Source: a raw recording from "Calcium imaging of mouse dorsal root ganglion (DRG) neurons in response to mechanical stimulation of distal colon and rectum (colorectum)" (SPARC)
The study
The authors image mouse dorsal root ganglia (DRG) still connected to the colorectum ex vivo, to characterise how colorectal afferents respond to mechanical, osmotic and inflammatory stimuli and in which ganglia they lie.

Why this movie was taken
It is one of many recordings, across ganglia and stimuli, made to find responding neurons. It shows the T13 DRG of a male mouse, 26.4 weeks, zymosan group; the file name indicates mucosal shear (fluid flow along the colorectal lining; 20-30 ml/min in the study). VGLUT2 sensory neurons express GCaMP6f (brighter when calcium rises); only a small share serve the colon. Widefield. Top: fluorescence as deposited, reduced in size. Bottom: same field, aligned, each spot's rise over baseline relative to its surroundings (black none, white 4%), lightly smoothed; it hides field-wide changes, and focus shifts, movement or debris can light it up; rings or crescents are probably dust. 175 frames, 0 to 34.8 s, one in 12 of 2100 kept, so brief events may be missed. Stimulus onset and scale are not recorded; the record's frame rate and pixel size do not fit this file.

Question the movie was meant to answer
Do any neurons in this ganglion change calcium during mucosal shear, and if so, which and when?

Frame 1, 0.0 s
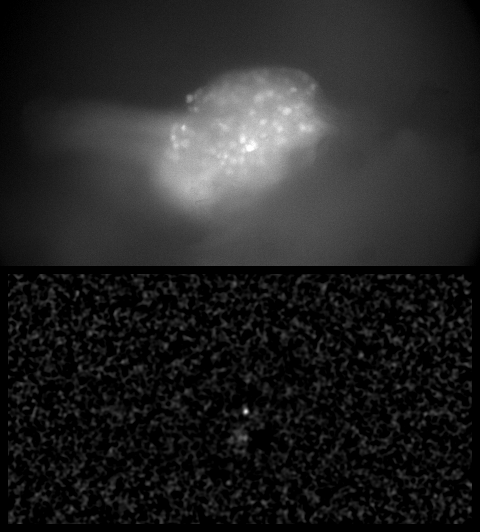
The T13 ganglion holds the cell bodies of sensory neurons whose axons run out to the body and viscera and in to the spinal cord. Only a small share of those here supply the colon. In such afferents, deformation of an ending in the gut wall opens mechanically gated channels. If the depolarisation triggers spikes, they travel along the axon and can invade the soma, where voltage-gated calcium channels open and GCaMP6f brightens. A soma's signal therefore reports firing that may have begun centimetres away. The experiment asks whether fluid shear along the mucosa recruits any of these neurons, in an animal from the zymosan group, where inflammation may have altered excitability.

At this moment most of the ganglion is quiet. Many round somata glow steadily, but that brightness mixes reporter level, resting calcium and depth, so it does not mark activity. One compact, soma-sized spot beside the brightest cell cluster is already above its baseline, which suggests a neuron with raised calcium, perhaps firing spontaneously or already driven. A fainter, diffuse patch nearby could be deeper, out-of-focus cells or a slight focus shift. Since shear onset is unknown, neither can yet be tied to the stimulus.

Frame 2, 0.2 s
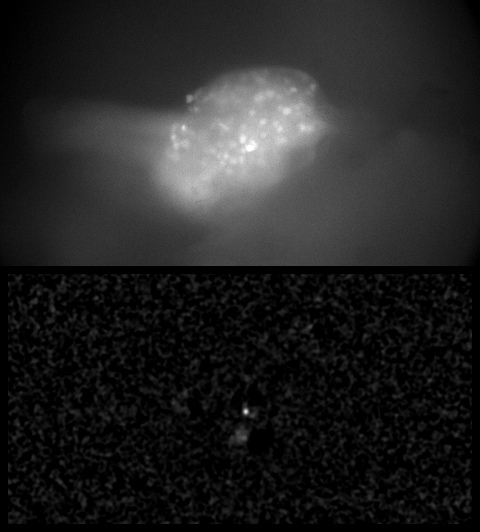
No further neuron is recruited over this interval: the rest of the ganglion stays at the level of frame-to-frame flicker. The soma beside the brightest cluster keeps its raised signal at about the same strength and in the same place, so it is not random noise. A steady level over 0.2 s does not show continued spiking, because GCaMP6f in a soma typically takes a few hundred milliseconds or more to fade after calcium has entered. The neuron could be firing steadily or could have fired just before the recording began.

The diffuse patch nearby also persists, now next to a clearer area with no rise. The ganglion holds still, so displacement explains that pairing poorly. Deeper, out-of-focus cells at different calcium levels would look like this, but nothing has changed yet, so I would not count it as a response. Whether the soma's signal decays or holds over the coming seconds will be more informative.

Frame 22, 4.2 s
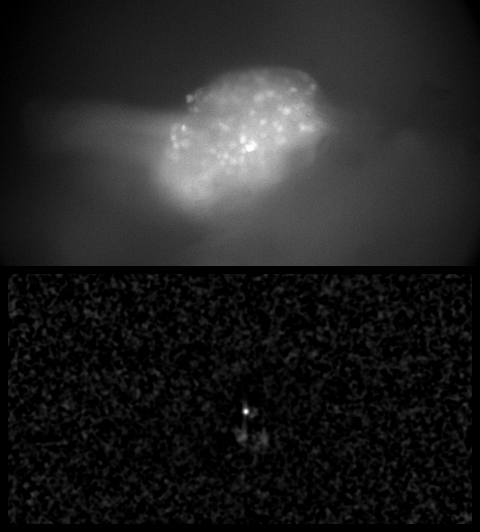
The neuron beside the brightest cluster has probably fired again. Its GCaMP6f signal sinks over roughly the first 2.5 s without reaching baseline, then climbs from about 2.8 s and is stronger now than at the start. That fits calcium being cleared while firing slows or pauses, followed by renewed spikes reopening somatic calcium channels. Neighbouring somata keep their brightness, so focus drift is an unlikely cause. Without a known shear onset, ongoing discharge and a stimulus response look alike.

A second cell is losing calcium. A small, resolved soma at the edge of the diffuse patch holds its fluorescence until about 1.6 s, then dims by roughly 4% by 4 s, so it had probably been active when the recording began.

The patch persists, and the clear area beside it brightens by about 4% between 0.4 and 2 s to become a second patch. Both are broader than a soma, but the tissue does not move, so out-of-focus neurons changing calcium explain them at least as well as debris. The faint streak joining them to the first soma is no evidence of an axon. A spot that flashed at 2.8 s lay just outside the ganglion, so it was probably debris.

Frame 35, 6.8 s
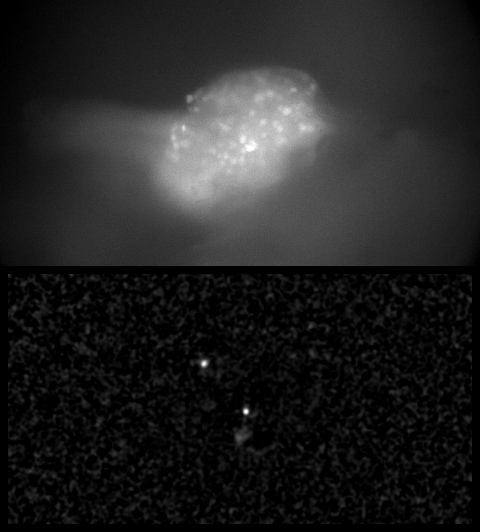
A second neuron has probably begun to fire. A soma just inside the ganglion's margin, well apart from the first active cell, rises above the flicker at about 5.2 s and strengthens by some 5% through 6.8 s, and a small cell is now visible there in the raw fluorescence. GCaMP6f typically responds to a single spike within about a tenth of a second, so a climb lasting over a second suggests calcium adding up across repeated spikes. The signal stays compact and fixed, without a paired deficit, which favours calcium entry over movement.

The first neuron keeps its high signal, so its renewed discharge probably continues. The two rises began about 2.5 s apart; shear could recruit endings with different thresholds or locations, but independent spontaneous firing remains possible. The small soma that had been dimming reaches its lowest level at about 5 to 6 s and has partly recovered by 6.8 s.

The blurred patch to one side fades back into a deficit while its neighbour persists. Because the ganglion stays still, this fits calcium falling in a deep, out-of-focus cell better than displacement.

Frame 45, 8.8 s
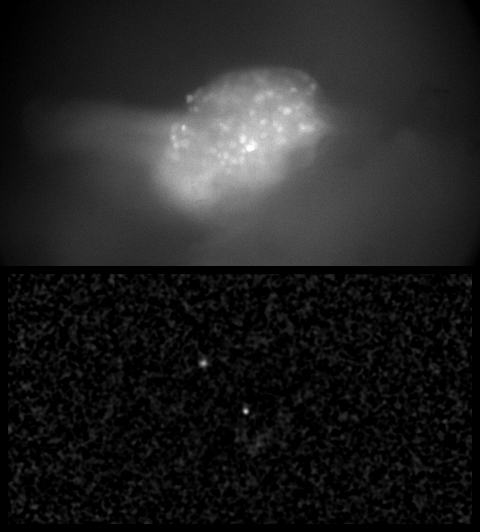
Both active neurons are now probably firing less, so calcium is being cleared from their somata faster than spikes bring it in. The neuron near the margin reaches its strongest GCaMP6f signal at about 7.2 to 7.4 s, then loses nearly half of its rise over the next 1.4 s. The neuron beside the brightest cluster, past its peak since about 6.4 s, declines more gently. Neither has returned to baseline, so these falls could reflect slower firing or the tail of bursts that have ended.

The overlapping declines might mean adaptation of the endings or weakening drive, but two independent bursts would look similar. A focus change is unlikely to have dimmed both, because the steady somata around them keep their brightness and sharpness. The blurred patch beside the first neuron fades while the deficit next to it fills, opposite changes that two deep cells could make independently. The small soma beside the patch makes only a brief partial rise near 7 s.

A faint spot near the opposite margin at 7.2 to 7.4 s lies just outside the ganglion, where the flash at 2.8 s occurred, so I would not count it as another neuron.

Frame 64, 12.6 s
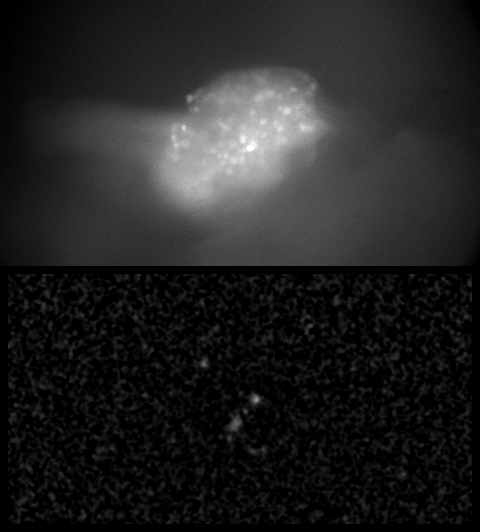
Calcium is falling in both established neurons, probably because their bursts have slowed or stopped. The neuron beside the brightest cluster continues its gradual decline, pausing near 9.4 s, and leaves only a faint trace by 12.6 s. The marginal neuron fades into the flicker by about 11.6 s, then reappears from about 12.2 s, possibly a renewed discharge.

The small soma near the blurred patches takes up calcium again: it rises by about 3% from 10.2 s, stands out as a compact spot by 11 s and eases by 12.6 s. A further soma, toward the ganglion's tapered end, may have fired briefly: a compact signal is present by 9.4 s and fades through 10.8 s, the quick rise and slower decay expected after a few spikes.

A stronger spot beside the first neuron appears at about 11.8 s and brightens by 12.6 s. It lies on a broken ring with a blurred patch and a crescent, which raises the possibility of dust, but it is compact and fixed while the tissue stays still, so a newly recruited neuron is more likely. These cells rise and fall at different times, which argues against one shared focus change. No rise can yet be tied to shear.

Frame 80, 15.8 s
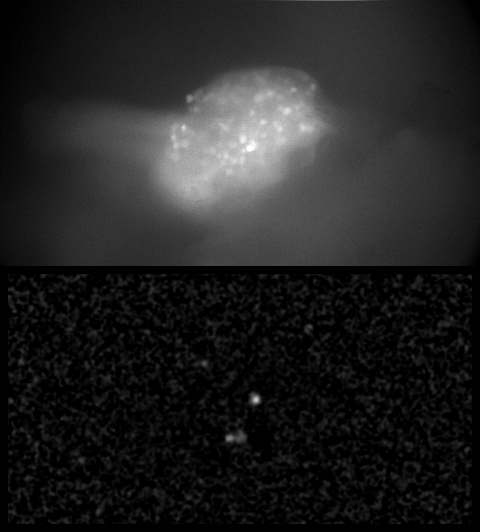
A third neuron is probably firing repeatedly: the spot beside the first neuron keeps a compact, fixed GCaMP6f signal while the broken ring around it disperses by about 14.2 s. It is strong at 13.0 to 13.8 s, dips at about 14.2 s, then recovers by 14.6 s and stays high with smaller dips, as if calcium were cleared in pauses and then replenished by renewed spikes. The neuron beside the brightest cluster stays close to baseline, so its earlier discharge has probably ended.

The marginal neuron is active again, with a weaker rise that lasts to about 14.8 s and then fades.

The small soma is not newly recruited but returns: its signal dips at about 13.2 to 14.2 s, then climbs from 14.4 s and is strong by 15.8 s, which suggests another bout of spikes. A blurred patch adjoining it brightens over the same seconds while the area beyond darkens. With the ganglion still, that patch is probably a deeper cell or scattered light from one, rather than displacement. This staggered activity still has no demonstrable link to shear.

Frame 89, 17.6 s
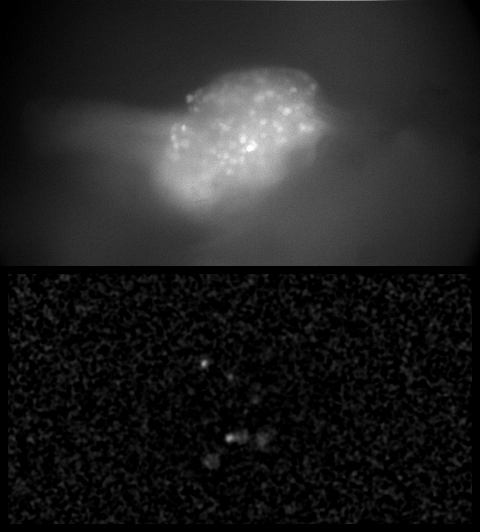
The third neuron has probably stopped firing just as several other cells take up calcium. Its GCaMP6f signal holds to 16.0 s, eases by 16.4 s, drops sharply by 16.8 s and is almost gone at 17.6 s, as expected if calcium entry ceased. The small soma keeps its signal and brightens slightly by 17.6 s as its blurred neighbour weakens, which favours repeated spikes in that cell.

The marginal neuron, nearly silent at 16.4 s, gains about 2% by 16.8 s and stays up, probably another burst. The neuron beside the brightest cluster also rises again by 16.6 s, but only for about a second. A broad patch that had been a deficit brightens by nearly 3% between 16.2 and 16.8 s. The ganglion does not shift and the steady somata nearby do not change, so movement or focus is a poor explanation for these near-simultaneous changes in opposite directions. A common input could produce them, as could chance among cells that are already waxing and waning.

A second broad patch emerges by 17.6 s; it is larger than these somata and may be a cell below focus.

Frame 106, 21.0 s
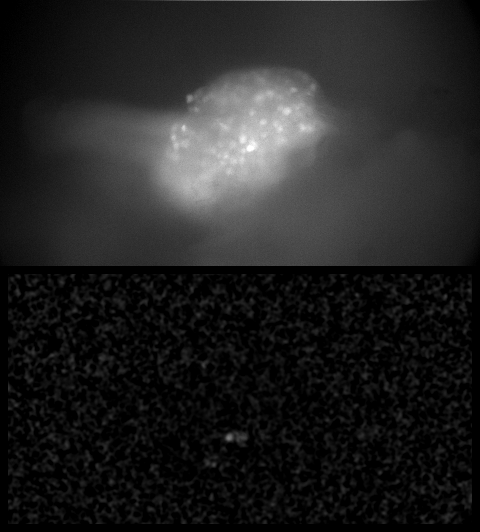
The marginal neuron has probably completed another burst: its GCaMP6f signal climbs to a peak at 18.2 to 18.8 s, then falls steadily through 19.8 s and is nearly lost by 20.4 s. Calcium clearance overtaking entry as spikes slow or stop would give this course. The peak and much of the fall occur while the ganglion stays still and other somata hold steady, so the rise is good evidence of a calcium change in this cell. Its repeated episodes could be intermittent shear drive or spontaneous bursting.

The small soma with the blurred neighbour stays raised throughout, peaking at about 18.4 to 18.8 s and losing roughly a third of its signal by 21.0 s. That could be sustained, slowly adapting discharge.

A faint compact spot inward of the marginal neuron, present since about 16.4 s, fades after 18.2 s, too weak to count securely. The two other broad patches also recede, at different times, as separate deep neurons might while calcium clears. Most of the ganglion is quiet.

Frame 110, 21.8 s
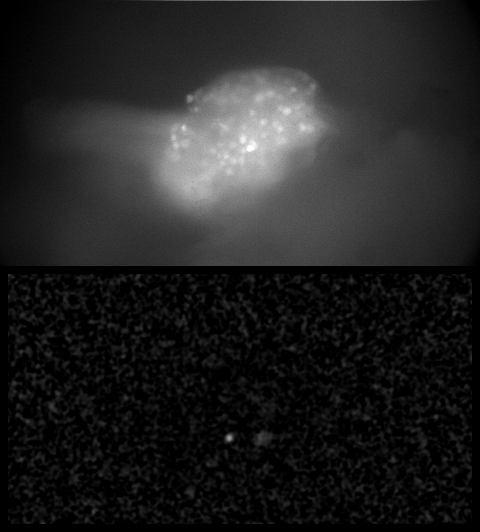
The small soma is probably still firing, and its calcium rise is independent of the blurred patch that shadowed it. Its GCaMP6f signal stays compact and fixed and strengthens slightly through 21.8 s, while the neighbouring patch fades at 21.2 s and is gone by about 21.4 s. One cell keeping its calcium as the other loses it fits two separate sources, probably the sharp soma and a deeper cell beside it. Raised calcium for about 7 s since 14.4 s fits repeated spikes replenishing what the cell clears, as a slowly adapting afferent or a spontaneously active cell might do, although a slow clearance tail could contribute.

As that patch goes, the broad one farther from the soma brightens again by 21.8 s, in the same place as at 17 to 19 s. It is larger than a cell in focus, so it is probably a deeper neuron, or debris resting there. A compact spot that flashes from 21.2 to 21.6 s lies just outside the ganglion, where earlier flashes occurred, so I would not count it as a neuron. The marginal neuron stays quiet.

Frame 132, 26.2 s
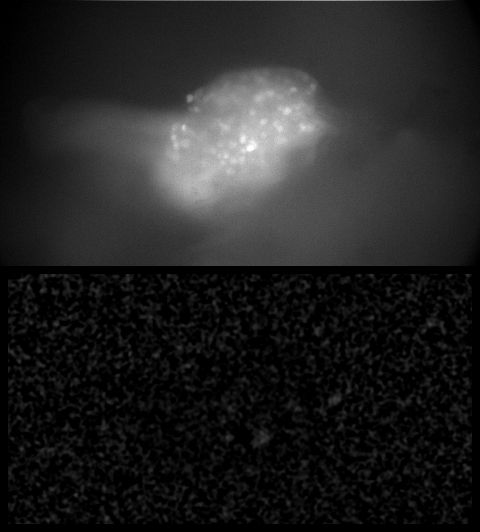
The small soma has probably slowed its sustained firing, in two steps. Its GCaMP6f signal peaks at 22.0 s, falls by about half by 22.6 s, then holds at that lower level until about 25.6 s and is faint by 26.2 s. The first drop takes only about half a second, so calcium clearance here is fast, and the 3 s at half strength are more likely slower continued discharge than a clearance tail. Waning drive, adaptation or the end of a spontaneous burst would all fit.

The broad patch farther away persists throughout and is strongest near 23 s, so it does not follow the soma's fall; the area between them sinks into a deficit as the patch that once adjoined the soma stays dim. Such independent courses in still tissue suggest separate cells at depth. Another blurred, elongated patch builds from about 22 s at the margin of the tapered end; it is faint and has no cell shape, so I would not count it. No other soma is clearly recruited.

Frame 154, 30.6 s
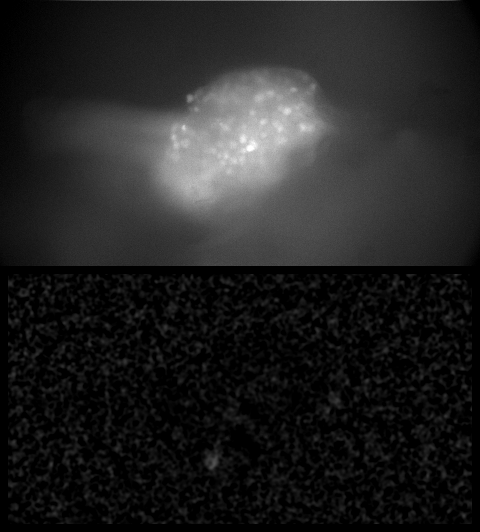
A deeper neuron in the ganglion's broad lobe, away from the tapered end, may have begun to fire again. A blurred rise builds from about 27.6 s, becomes a distinct spot by 29.2 s, peaks near 29.8 s and eases slightly by 30.6 s. It occupies the same place as the broad patch that rose and receded between 17 and 21 s. A climb lasting over a second fits calcium accumulating across repeated spikes. The spot is wider than the sharp somata and no cell is resolved there in the raw fluorescence, as expected for a neuron below focus; its return in still tissue makes drifting dust less likely. I would hold it as a candidate.

The small soma is lost in the flicker by 27.0 s, so its sustained discharge has probably ended, although it brightens faintly for a moment near 28.8 s. The broad patch farther from it fades gradually. The patch at the tapered end lingers, briefly more compact at 29.8 s, too weak to count as a neuron. A link to shear remains untested.

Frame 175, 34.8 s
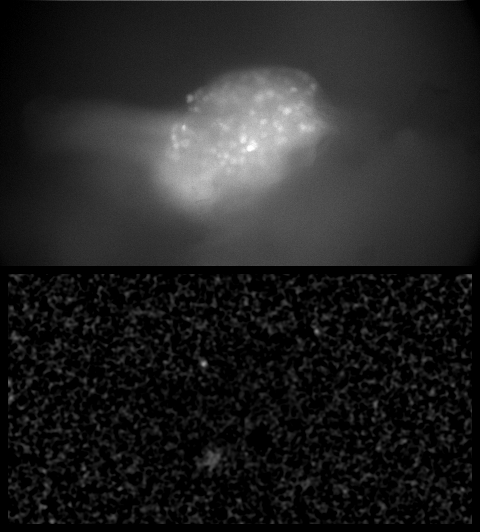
The marginal neuron has probably begun another burst. Its GCaMP6f signal is absent at 30.6 s, appears by 31.2 s, strengthens to 32.8 s and stays high to about 34.0 s. A compact, fixed rise sustained for about 3 s fits repeated spikes adding calcium faster than the soma clears it. It is weaker at 34.8 s, but the flicker is greater then, so I cannot tell whether firing has slowed. It is centred on the same point as every earlier episode, well within one cell's width, so this is the same neuron.

The deeper candidate stays raised in the same place and strengthens slightly to 34.2 s, which suits a neuron below focus better than passing debris, though its ragged outline leaves doubt. The small soma rises weakly at about 31.2 s and again near 33 s, then fades, while the broad patch beyond it loses about 2%.

As the recording ends, a few cells have shown plausible, staggered calcium rises while most of the ganglion stayed quiet. Selective recruitment by shear and spontaneous bursting, perhaps promoted by inflammation, both remain possible without a known stimulus onset.

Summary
The T13 ganglion houses sensory somata. Spikes arising in distant endings can invade them, open calcium channels and brighten GCaMP6f. Here a few cells changed calcium in separate, slow episodes while most stayed quiet. The neuron beside the brightest cluster was already raised at 0.0 s, sagged, climbed again from 2.8 s, peaked near 6 s and faded gradually to 12.6 s, with a brief return at 16.6 to 17.4 s. The marginal neuron rose from about 5.2 s, peaked near 7.3 s and decayed. It was weakly active again at about 12.2 to 14.8 s, then more strongly at 16.8 to 20.4 s and from 31.2 s, still raised at the end. A third neuron, next to the first, was active from about 11.8 to 16.8 s. A small soma waxed and waned throughout: raised until 1.6 s, lowest near 5.5 s, up at 10.4 to 12.6 s, high from 14.4 to 22.0 s, half as strong until 25.6 s. Broad patches rose and fell at fixed places while the tissue stayed still, so they were more likely deep, out-of-focus neurons than displacement.

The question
The movie answers this partly. Calcium changes in four somata. The marginal neuron is the most convincing, because its compact signal returns at one point (6.8, 18.2 to 18.8 and 34.0 s). The small soma, a resolved cell, and the third neuron (13.0 to 16.0 s) are nearly as secure; the first neuron (0.0 to 12.6 s) is probable, beside a very bright cluster. A deep cell in the broad lobe (17 to 21 s and from 28 s) and the other broad patches are candidates. A brief tapered-end signal (9.4 to 10.8 s) should not be counted. Without stimulus onset, no change can be assigned to shear, nor can these cells be called colonic. Spots matching the first, third and small somata also wax and wane in a recording of the same field labelled as distension, so their activity is not specific to shear and may be ongoing. Because the frame rate is unverified, the order is firmer than the durations.

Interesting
1. The rises are slow. No counted soma gained 3% between frames 0.2 s apart, whereas one soma in this mouse's L6 ganglion, in a distension recording, jumped about 8%. In related work on colorectal afferents, evoked transients were defined by a 3% rise within 200 ms and GCaMP6f resolved single spikes up to 4 Hz (PMC6513768). Fast tonic firing, or calcium entry without spikes, could give these smooth climbs. My confidence is good for the slowness, low for its cause. Simultaneous intracellular recording, or blocking sodium channels, would separate them.

2. The marginal neuron and the small soma are active in repeated episodes at irregular intervals. This could be intermittent mechanical drive or spontaneous bursting. I am confident of the recurrence, not of its cause. Recording before, during and after flow, then silencing the colonic nerve supply, would test it.

3. At 16.4 to 16.8 s the marginal neuron, the first neuron and one broad patch rise while the third neuron falls, though steady somata do not change. This could be a common input, chance, or local interaction through satellite glia, whose coupling increases after colonic inflammation in mice (PMC4602093). My confidence is low, since it happens once. Repeated trials with a recorded flow onset, gap-junction blockers and saline-treated controls would help.

